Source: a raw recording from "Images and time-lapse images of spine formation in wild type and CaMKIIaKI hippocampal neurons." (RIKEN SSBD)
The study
The authors ask how CaMKIIalpha kinase activity and the small GTPase Rap1 regulate dendritic spines of mouse hippocampal neurons. Other movies in the set show a Rap1 FRET sensor in dissociated neurons treated with a CaMKII inhibitor or its inactive analogue.

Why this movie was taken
It is the wild-type member of a pair assaying actin turnover in one spine; the other is from a kinase-dead CaMKIIalpha (K42R) knock-in mouse. The neuron is in an organotypic hippocampal slice (19-22 days in vitro), imaged by confocal microscopy. Left, DsRed2 cell fill (magenta); middle, photoactivatable GFP-actin (green), which becomes fluorescent after violet light; right, merge. Channel identities are inferred. A 200 ms pulse of 405 nm light marked actin in a single spine, apparently between frames 2 and 3. There are 23 frames, 15 s apart: two baseline (nominally -30 and -15 s; exact gap around the pulse unknown), then 0 to 300 s. Each panel is 6.4 x 6.6 µm. Smoothed, fixed contrast, gamma 0.75, no bleach correction applied here. Black margins probably come from drift alignment; single plane or projection is not recorded.

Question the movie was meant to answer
How does the signal of actin marked in one wild-type spine behave over the following 5 min?

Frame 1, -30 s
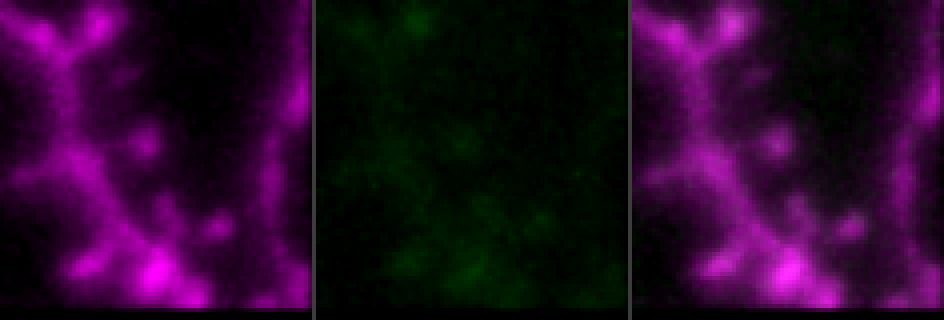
A hippocampal pyramidal-type neuron (probably; the cell type is not stated) carries its excitatory synapses on dendritic spines, small heads joined to the dendrite by thin necks. DsRed2 fills the cytoplasm and shows a dendrite with several protrusions. One small, roundish head stands well clear of the shaft, its neck barely resolved because so thin a neck holds little dye. A second neurite runs nearby.

Work in other neurons shows that a spine's shape rests on branched actin filaments that treadmill: subunits join at barbed ends, mostly near the membrane, and leave at pointed ends after cofilin severing. Most spine filaments renew within a minute or so, while a smaller, stable pool lasts many minutes. CaMKIIα can influence this balance through its kinase activity and, with CaMKIIβ, by binding and bundling filaments.

The coming violet pulse will tag the actin present in one spine. Loss of tag will then report subunits leaving filaments and escaping through the neck, with some bleaching mixed in.

For now the PA-GFP-actin is essentially dark. Its faint signal over the dendrite and some heads is probably slight unprompted activation, autofluorescence or DsRed2 bleed-through, so it sets the baseline and says nothing yet about turnover.

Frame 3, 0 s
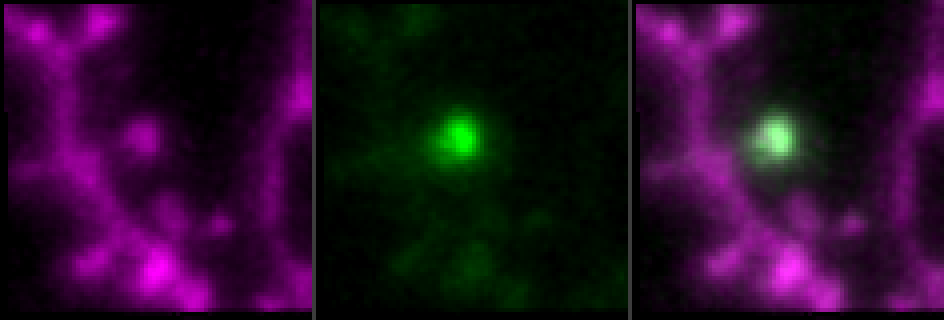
The violet pulse has tagged the actin inside the isolated spine head, giving a starting point for following its turnover. PA-GFP-actin there jumps from near baseline at -15 s to very bright, while neighbouring heads stay about as dim as before. The jump reflects activation of PA-GFP already present, not new actin or polymerisation. The shaft beside the spine also brightens faintly, to about one and a half times its baseline and more than the empty tissue on the head's far side, so a little tagged actin has probably already left through the neck, although glare from the head adds to it.

The pulse marks monomers and filaments alike. Free monomers exchange between spine and dendrite in under a second in other work [PMC4122166], so if this image came even seconds after the pulse, most of the remaining tag is probably in filaments. A very narrow neck could also hold monomers back. The tag's peak lies slightly away from the dendrite, but the offset is under 0.1 µm and partly clipped, too small to place actin within the head.

DsRed2 in the head also rises, by about 40%, and the head looks slightly broader, while other heads do not brighten. The rise has nearly the same spatial profile as the tag, so it is probably very bright GFP leaking into the DsRed2 signal; brief swelling or a focus change cannot be excluded. In cultured neurons, tagging spines with violet light did not change their size [PMC4122166].

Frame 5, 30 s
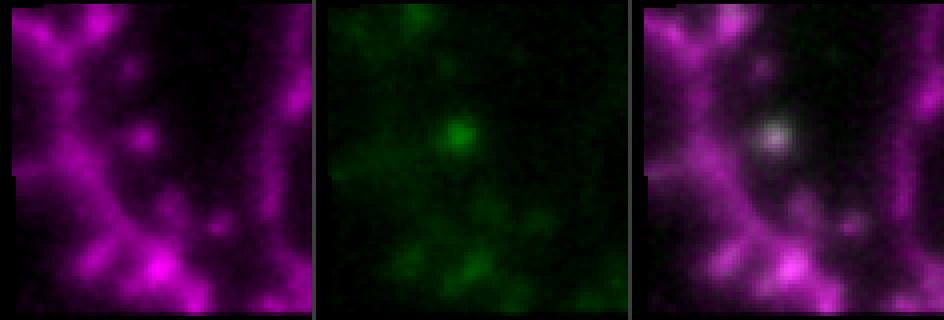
The spine is rapidly losing its tagged actin, as expected if most of its filaments are treadmilling. Subunits released at pointed ends probably enter the monomer pool, and those that leave through the neck are replaced by dark actin from the dendrite. PA-GFP-actin above baseline falls to about 56% of its 0 s level by 15 s and about 24% by 30 s. The brightest part was slightly clipped at 0 s, so the true loss is a little larger.

DsRed2 in the head returns by 30 s to its level before the pulse, as expected if the extra signal at 0 s was GFP leakage, though a brief swelling that subsided would look alike. The spine itself persists while its actin is exchanged. Another faint head appears nearby at 30 s, through focus or motility, but neither easily explains a loss mainly of tag.

Meanwhile PA-GFP-actin rises across the dendrite and most other heads, to roughly one and a half times baseline by 30 s, reaching the more distant dendrite later than the shaft beside the spine. DsRed2 in the dendrite dims slightly over the same time, so focus is a poor explanation. Tagged actin spreading from the spine, and perhaps captured in other heads, fits best. Stray activation is still possible, since the second neurite, not visibly connected, also brightens a little; imaging light alone is less likely, because the two frames before the pulse did not differ.

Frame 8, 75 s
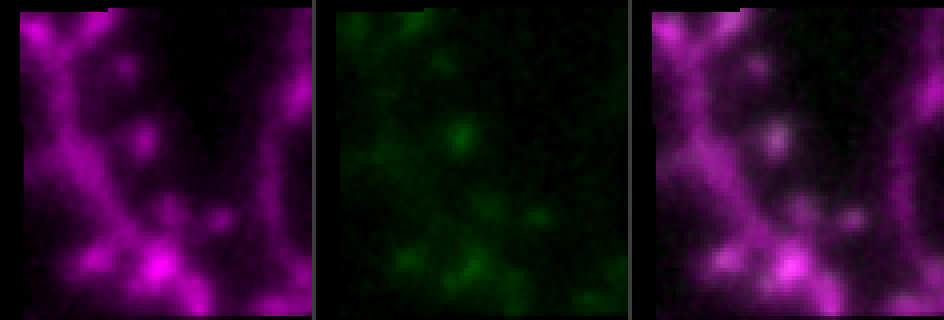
The spine has now exchanged most of its tagged actin, and the loss is slowing. PA-GFP-actin above baseline in the head drops to about 14% of its 0 s level by 45 s, then declines only gently to about 9% at 75 s, when it is only modestly brighter than in neighbouring heads. This fast-then-slow course fits a dominant pool of quickly treadmilling filaments emptying first. Had the early rate continued, only about 3–5% would remain at 75 s, and the slowing persists after allowing for the raised signal in the surrounding dendrite. A small, slower fraction is therefore likely, either slower filaments, perhaps bundled or crosslinked, or tagged subunits re-incorporated before they escaped. In one faint spine the two cannot be told apart, and neither yet amounts to a long-lived stable pool.

Most neighbouring heads keep roughly steady PA-GFP-actin. The exception is the small head nearer the dendritic branch, which brightens in both DsRed2 and PA-GFP-actin from 30 s and is clearest between 45 and 75 s. A rise in both markers points to the head moving into the imaged plane or enlarging, not to actin gain alone.

DsRed2 shows the tagged head persisting while its outline varies, broader toward the shaft at 45 s and more elongated by 60–75 s. Actin-driven shape fluctuation is plausible, but small focus shifts could do the same.

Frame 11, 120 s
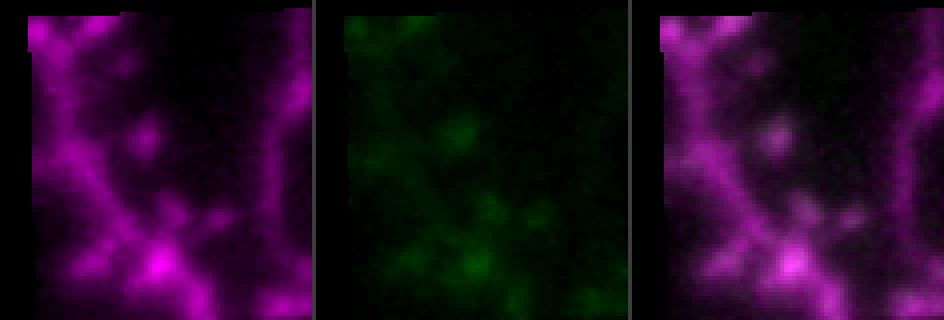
The spine has now exchanged nearly all of the actin that made it stand out. PA-GFP-actin in the head declines slowly from 75 s to 120 s, when it is about level with the untagged neighbouring heads. Whatever slow pool was holding tag at 75 s is therefore small, or close to the detection floor here. The baseline signal, and bleaching over repeated scans, make it impossible to say whether a few stable filaments remain.

DsRed2 shows the head still present at similar brightness, so filament replacement has probably kept pace with subunit loss. Its outline changes from rounder at 90 s to more tapered by 105–120 s, with no lasting growth or shrinkage.

The small neighbouring head nearer the dendritic branch fades in DsRed2 by 105 s and partly returns at 120 s, suggesting a focus shift or motility. Minor changes in tag are thus not safely read as turnover.

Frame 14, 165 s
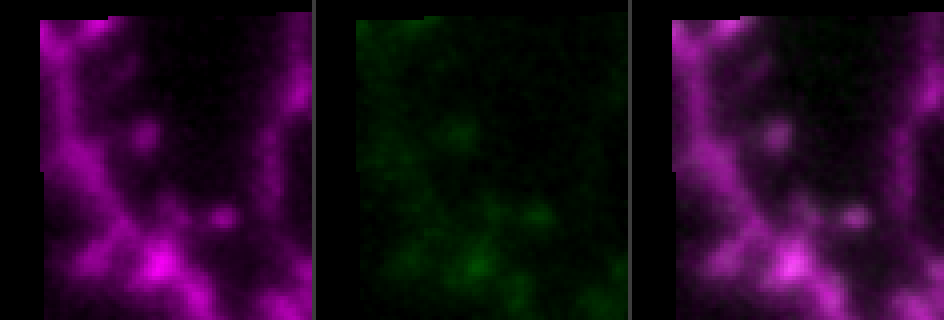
The tagged spine has passed its main phase of exchange, and little measurable turnover is left. PA-GFP-actin in the head dims only slightly from 120 to 165 s, ending a little below the brightest untagged neighbours. No sizeable stable pool is evident. The faint remainder could be a few slow filaments, re-incorporated tagged subunits or baseline signal, and bleaching could account for some of the small loss.

DsRed2 shows the head persisting at similar or slightly lower brightness, going from tapered at 120 s to rounder by 150–165 s. The spine therefore keeps its overall structure after most of its tagged actin has gone, which fits continuing replacement by unmarked subunits.

Untagged neighbours change unevenly: the small head near the dendritic branch shrinks to a faint streak by 165 s, while another, farther along the dendrite, becomes more compact and brighter as the one beside it dims. Spine motility could do this, but so could a slight focus shift or tilt, so these changes do not establish growth or loss.

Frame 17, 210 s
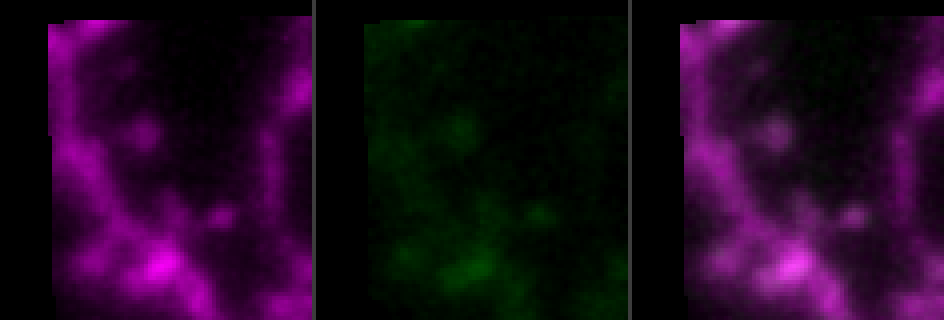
The tagged spine has reached a plateau, with no further net loss of marked actin that can be separated from flicker. PA-GFP-actin in the head stays faint from 165 to 210 s, slightly weaker at 180 s and back by 195 s. An untagged neighbour farther along the dendrite fluctuates at least as much, brightening at 195 s and fading by 210 s. A flat tag does not mean that actin has stopped turning over: filaments now built mostly from dark subunits can keep treadmilling unseen. A little stable or recycled tagged actin could remain, but baseline signal would look the same.

DsRed2 shows the head persisting, elongated at 180–195 s, then rounder, somewhat dimmer and slightly extended toward the shaft at 210 s. Continued actin remodelling probably allows such reversible shape changes, although a focus shift could also produce them. There is no sustained growth or retraction, so the spine still outlasts most of its originally marked actin.

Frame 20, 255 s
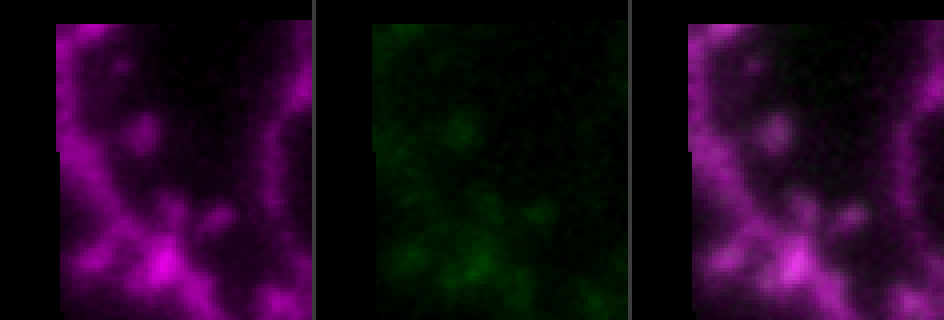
The tagged spine stays on its plateau, with no further actin exchange that can be resolved. PA-GFP-actin in the head dips very slightly at 225–240 s and is back at its 210 s level by 255 s, so there is no net loss. The brightest part of the untagged dendrite does dim by 255 s, in both PA-GFP-actin and DsRed2, which suggests bleaching or a focus shift there, not actin turnover. Any slow pool still holding tag is too small to separate from baseline.

DsRed2 shows the head reaching toward the shaft at 225 s, compact at 240 s, then slightly broader at 255 s. Such reversible changes fit a spine whose filaments, now mostly unmarked, probably keep remodelling, although focus could contribute.

The small head near the dendritic branch is a faint streak at 225 s but a compact spot again by 255 s. Its return argues that its earlier fading was motility or focus, not elimination of the spine.

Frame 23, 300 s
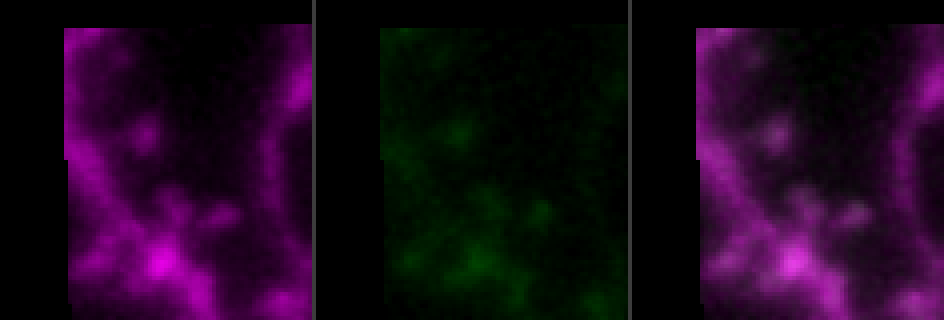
The tagged spine ends the movie on its plateau, still present but with almost none of its marked actin distinguishable from baseline. PA-GFP-actin in the head stays faint from 255 to 300 s, about 2% of its 0 s level above its own baseline, and untagged dendrite is raised above baseline by a similar proportion. A small brighter spot on the side away from the shaft at 285 s is gone by 300 s, so it is no more than flicker. DsRed2 shows the head dimming at 285 s and compact again at 300 s, without lasting growth or retraction.

Over five minutes, this wild-type spine lost nearly 90% of its tag within the first minute and about 95% by two. That fits a dominant, rapidly treadmilling pool refilled by unmarked subunits. In cultured neurons, photoactivated actin in mushroom spines decayed with a time constant of about 50 s, plus a stable pool of about 18% lasting many minutes [PMC4122166]; a pool of that size should still leave about a tenth of the tag here, so this small spine probably has a much smaller one. How far CaMKIIα kinase activity sets this rate cannot be judged from one wild-type spine; that needs the K42R movie and more spines.

The small head near the dendritic branch fades again by 300 s, probably through focus or motility as before.

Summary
Actin filaments inside a dendritic spine are known from other work to treadmill, adding subunits at one end and releasing them at the other, so a spine can keep its form while its actin is replaced. Here DsRed2 shows a small wild-type spine head well clear of its dendrite. At -30 and -15 s its PA-GFP-actin was near baseline. At 0 s the violet pulse had made the actin in that head very bright, with neighbouring heads little changed. About 24% of this signal was left at 30 s and 9% at 75 s. By about 120 s the head was level with untagged neighbours, and from about 165 s it stayed on a faint plateau to 300 s. Tagged subunits probably left filaments, escaped through the neck and were replaced by dark ones; PA-GFP-actin elsewhere in the dendrite rose to about one and a half times baseline by 30 s as the spine emptied. The head changed outline but persisted throughout, with no lasting growth or shrinkage, which fits assembly balancing loss. A brief rise in its DsRed2 at 0–15 s was probably GFP leakage, though short-lived swelling is possible.

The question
The movie answers much of it for this spine. Marked actin disappears fast and then slowly: about 56, 24, 14 and 11% remains at 15, 30, 45 and 60 s, about 5% at 120 s and about 2% from 165 to 300 s, no more than the rise in untagged dendrite. The early time constant is about 20 s. DsRed2 persists in the head, so losing the spine from view cannot explain this. The course fits a dominant, rapidly exchanging pool with a small slower fraction; a stable pool near the 18% reported in cultured neurons [PMC4122166] would have been visible at 300 s. The companion K42R spine lost its tag more slowly, with about 62% left at 30 s and 10% at 300 s, so if both were imaged alike, bleaching cannot account for the wild-type loss. The exact rate stays uncertain, because the 0 s peak is slightly clipped and the residue nears baseline. One spine per genotype cannot show that kinase activity causes the difference; that needs replicates.

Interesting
1. After the pulse, PA-GFP-actin rose in the untagged dendrite and most other heads, later at greater distance, while dendritic DsRed2 did not rise. Actin escaping the tagged spine may spread along the dendrite and be captured by neighbours. Confidence is moderate, since stray activation could contribute and a second neurite also brightened slightly. Repeating the imaging without the pulse, and imaging every second after it, would test this.

2. At 0 s the tag peaked slightly on the side of the head away from the dendrite. Actin may be denser near the synaptic face, or the pulse may have been off-centre. Confidence is low, because the offset is under 0.1 µm and partly clipped. Super-resolution imaging of actin with a postsynaptic marker, and shifted pulses, would separate these.

3. The small head near the dendritic branch repeatedly faded and returned (barely visible at first, clearest at 45–75 s, a streak at 165 and 225 s, compact at 255 s, faint at 300 s). It may be a motile or immature protrusion. Confidence is low because focus could vary. Fast z-stacks, with and without blocking actin assembly, would tell.

